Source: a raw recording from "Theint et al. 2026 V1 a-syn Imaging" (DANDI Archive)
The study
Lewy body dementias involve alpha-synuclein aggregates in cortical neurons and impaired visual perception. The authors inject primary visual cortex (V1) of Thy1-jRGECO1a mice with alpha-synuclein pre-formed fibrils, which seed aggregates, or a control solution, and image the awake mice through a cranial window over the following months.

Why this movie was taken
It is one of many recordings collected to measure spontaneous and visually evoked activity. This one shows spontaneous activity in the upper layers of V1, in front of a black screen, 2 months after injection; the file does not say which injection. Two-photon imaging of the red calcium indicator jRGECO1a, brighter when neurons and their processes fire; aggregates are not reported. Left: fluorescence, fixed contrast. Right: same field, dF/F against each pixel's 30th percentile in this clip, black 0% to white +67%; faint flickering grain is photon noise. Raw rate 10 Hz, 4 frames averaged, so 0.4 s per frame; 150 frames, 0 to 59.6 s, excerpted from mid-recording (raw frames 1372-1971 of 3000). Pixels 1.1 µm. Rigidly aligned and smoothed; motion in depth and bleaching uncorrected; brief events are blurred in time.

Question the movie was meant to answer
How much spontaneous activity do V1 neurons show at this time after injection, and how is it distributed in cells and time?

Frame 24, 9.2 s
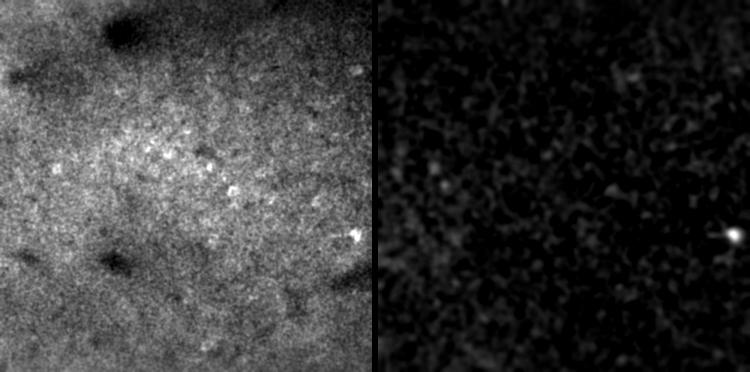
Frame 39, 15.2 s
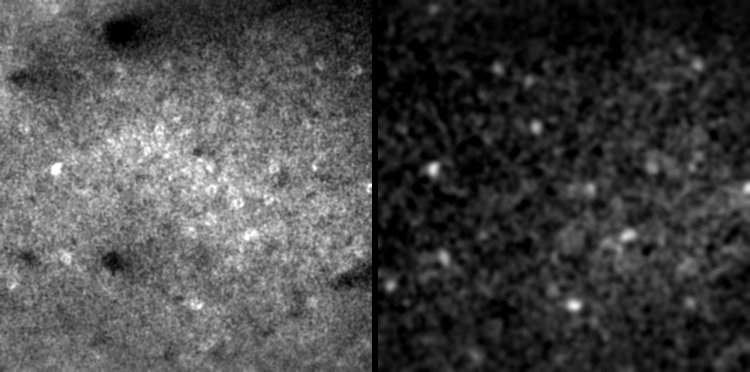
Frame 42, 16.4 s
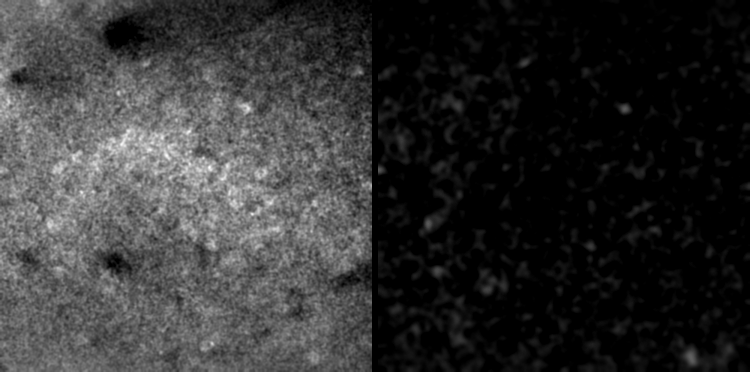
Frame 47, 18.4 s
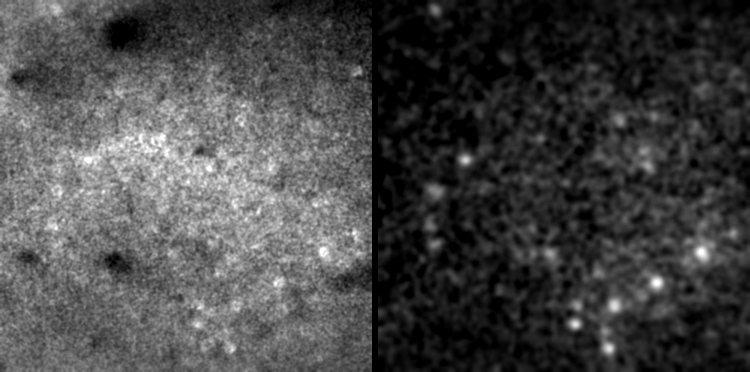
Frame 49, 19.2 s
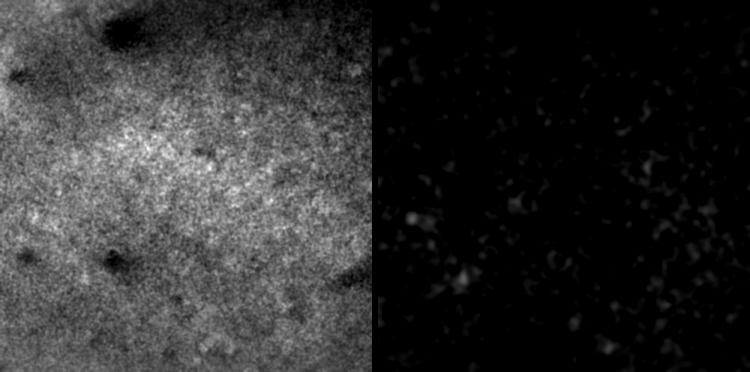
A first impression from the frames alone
The two 'dendrites' of the near-side neuron at 40.8 s overlie sites that light up separately at other times. At 40.8 s (frame 103) a curved process leaves the intense lower soma and a shorter signal lies opposite; note 14 reads both as back-propagation. Compared by eye across close-ups, the base of the arch passes through the place where the upper partner lights up at 8.4, 47.6 and 51.2 s. The opposite signal sits where a separate spot is lit at 18.4 and 50.8 s, when the lower soma is not evident. Two readings follow, both inference. The extra signals may be neighbouring neurons recruited together, with only the outer arch a true process. Or they may be dendritic segments of one neuron that can be active without its soma, which would mean compartment-specific calcium signals. This weakens the simple back-propagation account.

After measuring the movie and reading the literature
Two supposed dendrites overlap neighbouring cell-sized spots
Around one firing brain cell, two glowing "branches" lie over separate cell-sized spots that sometimes light up alone; the lower branch is probably a neighbouring cell, but the upper curved one matches the neighbouring spot poorly and may be a real branch.

First, what is missing: no z-stack or 10 Hz trace is available, so connection between the sites and onset order are untested.

A bright neuron seemed at 40.8 s to send a curved process upward and a short signal downward. The first reader noted that both overlie places lit at other times. That is seen and confirmed: three sites in a column return to the same positions.

How independent are they? In the left panel, with a one-frame margin, the lower cell is alone in 2 of 6 events, the upper site in 2 of 6 and the below site in 1 of 3. The reader's example at 18.4 s is clean; 50.8 s is not, since the upper site is on and the lower cell follows 0.4 s later. All three upper examples are next to lower-cell activity.

In averaged solo frames both sites are compact, like cell bodies (axis ratios 1.08 and 1.13 against a median of 1.23 for 95 sites), about 11-12 um wide. I infer separate somata, about 75%.

Does each account for its 'dendrite' at 40.8 s? After removing the lower cell, the downward signal matches the solo below site (r 0.69; 95th percentile of frames 0.63), and that site was already lit one frame earlier. The arch base does not match the upper site well: r 0.54, against 0.70-0.85 in seven other upper frames, and -0.05 one frame later. So the neighbour reading fits the lower signal, while the upper may be a true process.

Its owner is open. The arch occurs at the lower cell's brightest event, where 65 of 81 pixels clip, as back-propagation would predict. Yet the ridge moves about 10 px by the next frame and parts of its route light alone at 16.0, 25.2 and 42.8 s. A depth change at the second frame is not excluded.

Compartment-specific signalling is not needed. Lower-upper correlation, 0.42, ranks 2nd of 86 nearby pairs and is not explained by spill, but it falls to 0.17 when two episodes are left out.

Could the processing produce this? Four-frame averaging can merge successive events and hide their order; smoothing can bridge close sites; clipping hides the true peak; a 60 s excerpt limits event counts. None would create soma-sized spots at fixed positions.

Nearest opened paper: an unmixing study showing false transients from dendrites and neighbours; V1 layer 5 work warns of overlapping dendrites. What is left is one example. The same cells were not found in other movies, the source paper could not be opened, and injection type is unknown, so nothing follows about alpha-synuclein.

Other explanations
1. Back-propagation into an upper dendrite of the lower cell: about 40% for the arch; about 12% as the sole account of both signals. For: contiguous, only at the brightest lower event, poor match to the upper cell. Against: the ridge moves 10 px by the next frame and overlies sites lit alone; the bridge residual z 2.8 is matched at F122 and F61.
2. Compartment-specific signals of one neuron: about 10%. For: lower-upper r 0.42 ranks 2nd of 86 pairs 12-28 px apart, lower-below 10th of 86; ring control in other directions gives r of -0.23 to 0.22 around lower apart from the upper cell's own directions, so light spill does not explain it. Against: compact discs; without F103-104 and F128-131, r falls to 0.17 and 0.15, so coupling rests on two episodes.
3. Upper neighbour plus chain of cells and neuropil forms the arch: about 40%. For: F41, F64, F108. Against: poor template match at F103.
4. Motion or focus: about 15% for the moving ridge, about 5% for the sites. Fitted lateral shift predicts at most 0.03 dF/F, but F104-105 rank 8 and 11 of 150 on a defocus-like term.
5. Photon noise: about 10% for the arch route, about 2% for the sites.

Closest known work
Nearest: PMC8815790 (opened by passages). Same: its Figure 1 shows false transients from a dendrite and from an active neighbour within one neuron's trace. Differs: an unmixing algorithm, other recordings. Left as new: only this one example.
PMC6974354 (opened by passages): V1 layer 5 soma-dendrite calcium is highly coupled; smaller events fade distally; overlapping dendrites and movement mimic local events. Differs: sparse, reconstructed neurons.
PMC6664352 (opened by passages): review of back-propagation and neuropil contamination.
PMC6181368 (opened by passages): Thy1-jRGECO1a mice, layer 2/3 V1.
PMC8643497 (opened by passages): striatal fibrils raise S1 correlations during whisking; different area, injection and scale.
PMC4725109 (abstract only): distance is one factor in pairwise correlation.

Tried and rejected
- My first version said light spill inflated the correlations; the ring control does not support that, so it is withdrawn. Spill through the display smoothing at the gap remains possible.
- My first version used the missing arch at other lower events against back-propagation; clipping shows F103 was the brightest, so that is withdrawn.
- Local-background normalisation lowers the F103 peak; the left panel clips near the lower soma.
- Bridge residual inconclusive: z 2.8 at F103, matched at F122 (2.9) and F61 (2.8).
- Best-path search did not single out F103: 0.185, 95th percentile 0.224 of 276 soma events. The outer arch path ranked 4th of 150 frames; the whole path ranked 1st, but was drawn on that frame.
- Three of 5 frames bright on the F103 ridge (F64, F108, F112) are outside the F103-104 event.
- Correlations favour a one-frame lead of the other sites, too few events at 0.4 s to order.
- Registration to same-mouse movies failed.

